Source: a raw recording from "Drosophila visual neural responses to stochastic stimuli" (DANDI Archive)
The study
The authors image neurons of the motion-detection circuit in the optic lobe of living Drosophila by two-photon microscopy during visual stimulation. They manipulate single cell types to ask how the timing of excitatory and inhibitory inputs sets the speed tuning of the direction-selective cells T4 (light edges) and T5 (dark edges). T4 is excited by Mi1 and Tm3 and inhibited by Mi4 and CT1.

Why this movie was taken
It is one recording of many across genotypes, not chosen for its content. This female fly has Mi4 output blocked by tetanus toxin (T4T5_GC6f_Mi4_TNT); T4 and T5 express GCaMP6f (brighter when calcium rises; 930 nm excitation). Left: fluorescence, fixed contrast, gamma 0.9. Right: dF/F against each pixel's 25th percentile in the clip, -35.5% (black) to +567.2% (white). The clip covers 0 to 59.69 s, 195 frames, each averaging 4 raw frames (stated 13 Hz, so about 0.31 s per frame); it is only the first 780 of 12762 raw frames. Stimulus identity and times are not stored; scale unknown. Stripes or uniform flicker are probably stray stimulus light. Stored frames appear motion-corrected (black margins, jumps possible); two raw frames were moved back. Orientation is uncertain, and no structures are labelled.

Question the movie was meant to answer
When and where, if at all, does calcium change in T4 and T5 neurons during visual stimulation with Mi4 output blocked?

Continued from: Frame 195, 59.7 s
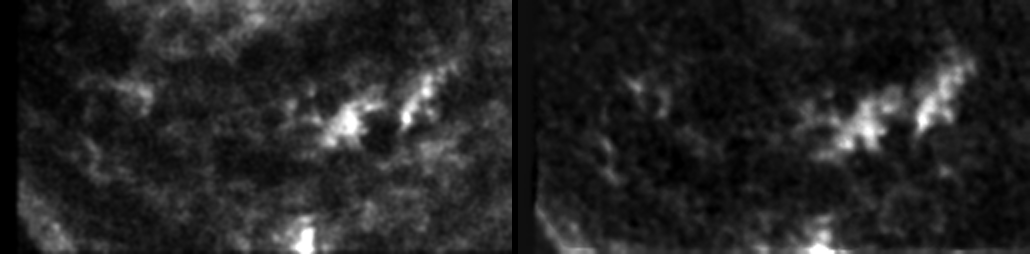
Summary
T4 and T5 neurons compute motion direction by comparing excitation and inhibition from neighbouring points in space. In this fly, tetanus toxin should stop Mi4 release and so remove part of T4's inhibition. GCaMP6f shows T4/T5 calcium rising in small, separate groups of neurites rather than across the whole population, in bouts that repeat. Three bouts, at about 6.5 to 14 s, 32 to 36 s and from 56.5 s to the end, start in the same places on the opposite side and pass to the far side; the first two then return through the centre. The activity patterns match closely (correlation about 0.6 to 0.9), and the crossing takes about 2 s in the first and third bouts but under 1 s in the second. Other groups respond between them, at 22 to 30 s and 47 to 56 s. The outer far-side neurites respond again and again from 8.6 to 23 s and from 33 to 45 s, and rest in between. Near-rest moments fall at 0 to 4 s, about 31 s and 46 s. A repeated visual stimulus driving successive retinotopic columns probably explains most of this, though gaps, overlaps and unequal delays show that it is not one smooth sweep.

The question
The movie answers this partly. Calcium does change in T4/T5 neurites with Mi4 output blocked: locally, repeatedly, and for a fraction of a second to many seconds. The tissue is near rest at 0.0 and 46.5 s; one far-side clump dominates at 13.8 s; several groups and the lower band are active together at 33.8 s; the centre-to-far-side neurites are strong at 59.7 s. Stimulus times are missing, but five other recordings of the dataset, two from control flies with Mi4 intact, show bouts in much the same windows, most clearly near 9 to 13 and 33 to 37 s. Visual drive is therefore likely, though not proven. In a Mi4-intact recording the background light, probably stray stimulus light, rises near 8 to 11, 32 to 37 and after 57 s and falls near 22 to 27 and 46 to 51 s. The three matching bouts may thus be light edges, which excite T4, and the others dark edges, which excite T5; that is a guess. T4 cannot be separated from T5 directly, nor direction layers from each other. Typical local responses last about a second here and in the controls, so one clip per fly shows no clear effect of the block. Tissue shifts also make edge signals and some fine branches uncertain.

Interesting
1. The outer far-side neurites were active through most of 8.6 to 23 s, with a near-complete gap at 15.7 to 16.0 s, and again from 33 to 45 s, but rested from 23.5 to 32.6 s and from 45.5 to 57 s. This alternation matches the probable bright phases, so sustained input during bright light is plausible; higher excitability or weakened inhibition could add to it. In the other Mi4-blocked flies and the controls, far less of the tissue stayed raised beyond 4 s, so the block alone does not explain it. That it outlasts indicator decay is fairly sure; the cause is not. Test: repeat known stimuli in several Mi4-intact and Mi4-blocked flies, with T4 and T5 labelled separately.

2. Activity passed from the opposite side to the far side at 8 to 10, 32.6 to 33.5 and 57 to 59.7 s, and came back at 11.1 to 11.7 and 34.2 to 35.7 s. Partly different neurites answer each way: the compact clump that leads the outward passage barely responds on the return. Fixed delays alone would not easily reverse the order, so features moving in opposite directions past direction-tuned cells are plausible. Confidence is moderate. Test: map receptive fields, then align activity to stimulus position.

3. Near-silence at 30.8 to 31.7 s ended in joint activity across separated groups by 33.2 s. Because other flies become active at nearly the same time in their own recordings, shared visual drive is more likely than a change in this fly's brain state. Confidence is high for the event, moderate for its cause. Test: record in darkness and under known stimuli while tracking behaviour.

